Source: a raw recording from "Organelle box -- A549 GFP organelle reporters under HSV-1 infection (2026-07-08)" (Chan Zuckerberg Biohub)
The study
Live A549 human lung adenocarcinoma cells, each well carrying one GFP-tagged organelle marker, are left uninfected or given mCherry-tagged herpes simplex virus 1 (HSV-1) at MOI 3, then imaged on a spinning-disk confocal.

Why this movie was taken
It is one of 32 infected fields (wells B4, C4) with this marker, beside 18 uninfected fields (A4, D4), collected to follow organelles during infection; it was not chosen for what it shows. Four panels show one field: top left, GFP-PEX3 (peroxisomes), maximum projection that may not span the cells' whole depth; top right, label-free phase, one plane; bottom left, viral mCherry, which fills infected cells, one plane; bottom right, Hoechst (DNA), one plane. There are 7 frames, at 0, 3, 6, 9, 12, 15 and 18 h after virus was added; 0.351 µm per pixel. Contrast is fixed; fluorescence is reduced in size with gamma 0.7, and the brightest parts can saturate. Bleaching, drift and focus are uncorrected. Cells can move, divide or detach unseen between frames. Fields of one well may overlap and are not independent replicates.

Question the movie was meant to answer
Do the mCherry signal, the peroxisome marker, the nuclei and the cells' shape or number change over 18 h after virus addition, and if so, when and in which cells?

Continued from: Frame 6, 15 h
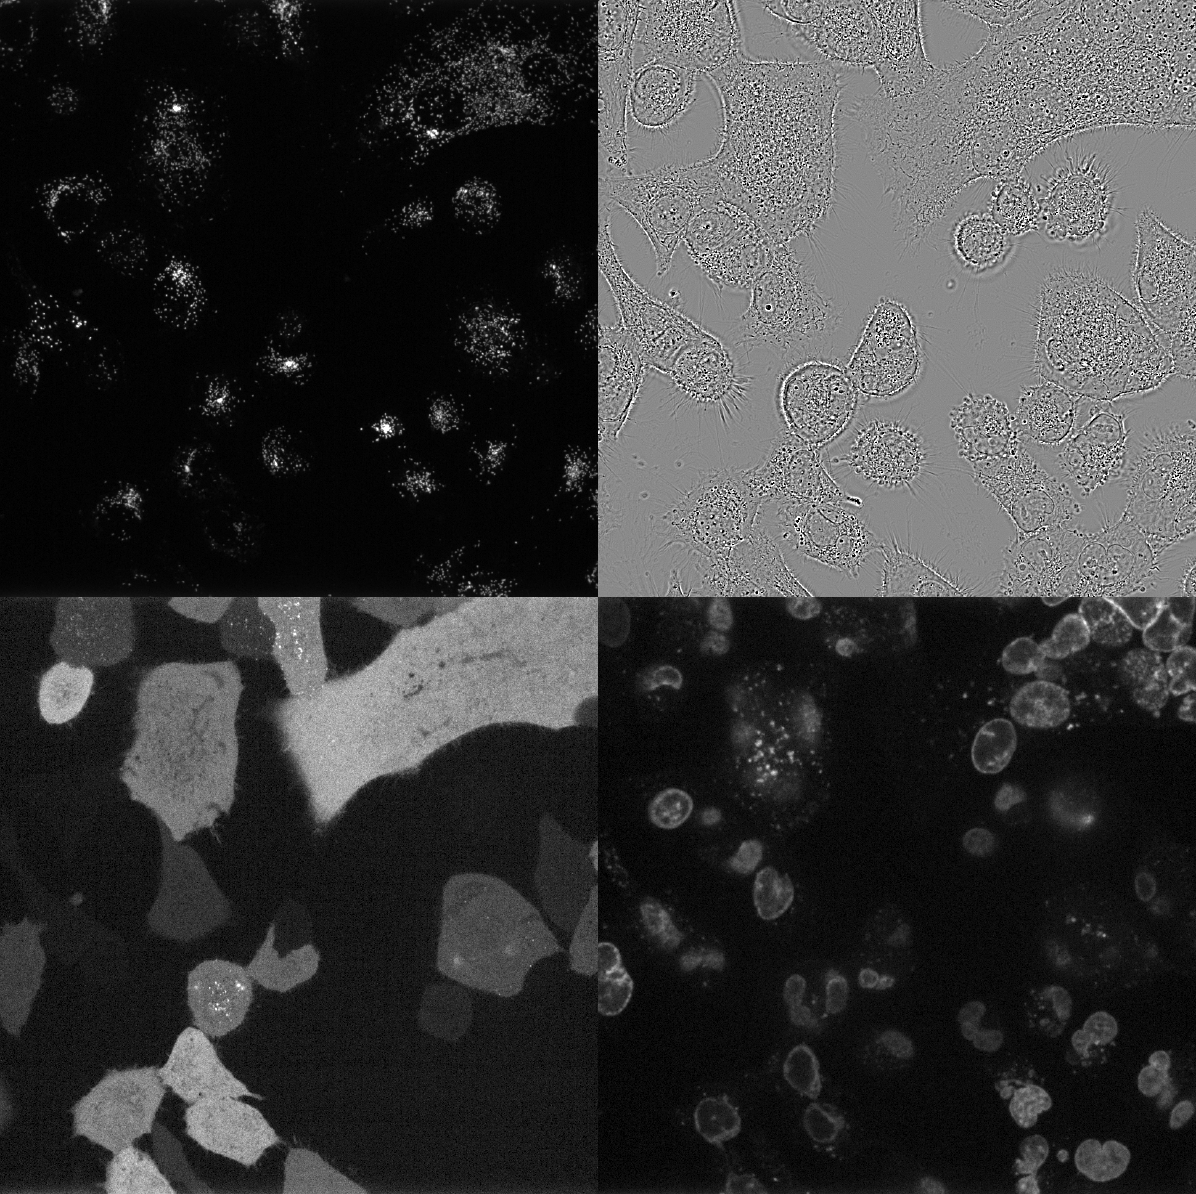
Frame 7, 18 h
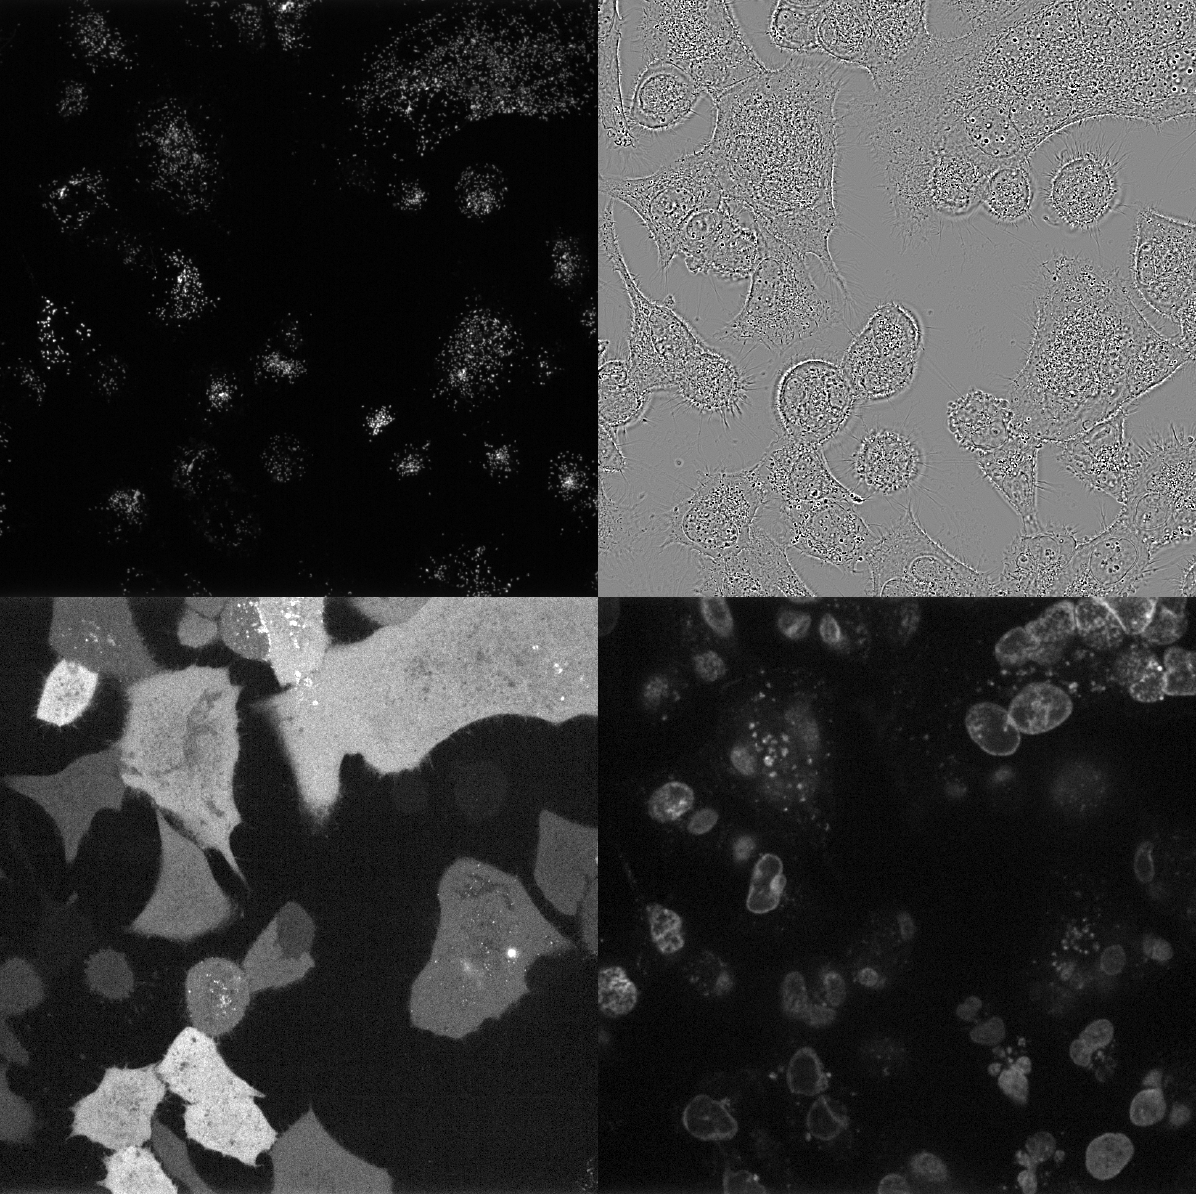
Viral gene expression keeps recruiting cells, but the earliest expresser has plateaued while the compact cluster climbs on to about 1.6 times its level. A cell with a Hoechst-rimmed nucleus and little mCherry at 15 h is now clearly positive, supporting reporter lag over an uninfected state. Two long-rounded cells barely exceed background and another remains negative, so rounding still does not track reporter level.

The first expresser is developing phase-visible vacuoles and new mCherry puncta, some in the same region, suggesting endolysosomal or autophagic stress. The third broad positive cell has spread over the site of a dim neighbour whose outline has vanished, and a small nucleus and a peroxisome cluster now appear within it, again as fusion would produce, though overlap or detachment would also fit.

The bright peroxisome foci have gone from the two earliest broad positive cells, whose puncta are now more even. Because those foci may have come from absorbed neighbours, this could be mixing of organelles in a shared cytoplasm; microtubule loss, which the viral protein ICP0 causes in other cells (PMC2882321), is another possibility. Clusters persist in several compact cells. Across the field the GFP-PEX3 puncta have dimmed by about 44% since 0 h, against 20 to 25% in uninfected fields, while their density per cell-covered area is little changed, so the infected cells probably lose marker rather than make more peroxisomes.

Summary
HSV-1 delivers its genome to the nucleus, and mCherry reports when viral expression has produced visible protein. No cell is positive at 0 or 3 h; at 6 h one broad cell carries a trace, while A549 cells round, re-spread and probably divide. By 9 h, three cells are clearly positive, others are marginal, and the monolayer retracts. By 12 h, more than a dozen are positive. At 15 and 18 h, compact cells overtake the earliest expresser, which levels off. This staggered onset probably reflects asynchronous infection, although secondary spread remains possible.

From 12 h, some nuclei have Hoechst-bright rims and darker interiors, as expected if replication compartments push host chromatin aside (PMC6832731). By 15 h, cells are mostly compact islands beside a few very broad cells, which seem to take in neighbours, probably by fusion. Peroxisomes stay punctate: dispersed in broad positive cells, clustered in many compact ones. Bright foci in two broad cells appear as neighbours' clusters seem to join them, then even out by 18 h. Vacuoles and mCherry puncta in the first expresser suggest late endolysosomal or autophagic stress.

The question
The movie answers much of it, helped by two uninfected and two other infected fields. The mCherry change is clear: a trace at 6 h, uneven at 9 h, widespread by 15 to 18 h. Nuclear rims (12 to 18 h) are convincing by eye, mainly in positive cells, and absent from the uninfected fields. Cells retract from 9 h: cover falls from about 94 to 73% here and falls in the other infected fields, while uninfected fields stay full or fill in, so infection of the well, not ordinary culture stress, is the likely cause. Yet mCherry-negative cells retract too, and some rounded cells stay negative or faint. In-plane nuclei hold near the mid-40s while uninfected counts rise, so growth seems to stall; cell loss is unresolved because fusion, detachment and rounding out of plane are not separable. GFP-PEX3 puncta dim by about 44%, against 20 to 25% uninfected, so bleaching explains only part. Puncta fall in the field with cell cover, but their density per covered area barely changes. The rise in peroxisome number reported for HSV-1 (PMC9366835) is therefore not seen, though crowding in compact cells could hide it.

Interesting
1. The first expresser holds many clustered nuclei, and it and two other broad positive cells appear to absorb neighbours, with nuclei and peroxisome clusters ending up inside one continuous mCherry outline (by 12, 15 and 18 h). This suggests selective virus-induced fusion. I am fairly confident for the first expresser, less so for the others, because cells can overlap and lobed nuclei were present at baseline. Membrane labelling, frequent imaging, mixed-colour cells and a fusion-defective virus would test it.

2. One bright cell partly surrounds a dim oval region at 15 and 18 h. It is probably a separate neighbour: at 9 and 12 h a distinct cell lies there with its own lobed nuclei and sparser peroxisomes, and its mCherry rises from background to clearly positive by 18 h. This favours delayed expression over resistance, and shows that contact does not always lead to fusion. Confidence is moderate; Z-stacks with a membrane label and ICP4 staining would settle it.

3. Larger, brighter peroxisomes recur in probably the same cell, or its descendants, from 0 to 18 h, where mCherry remains faint. They probably reflect pre-existing marker expression or impaired peroxisome division; an antiviral link is speculative. I am moderately confident in the persistence only. Tracking, endogenous PMP70 or catalase staining, and comparing starting peroxisome size with mCherry onset across many cells would test it.

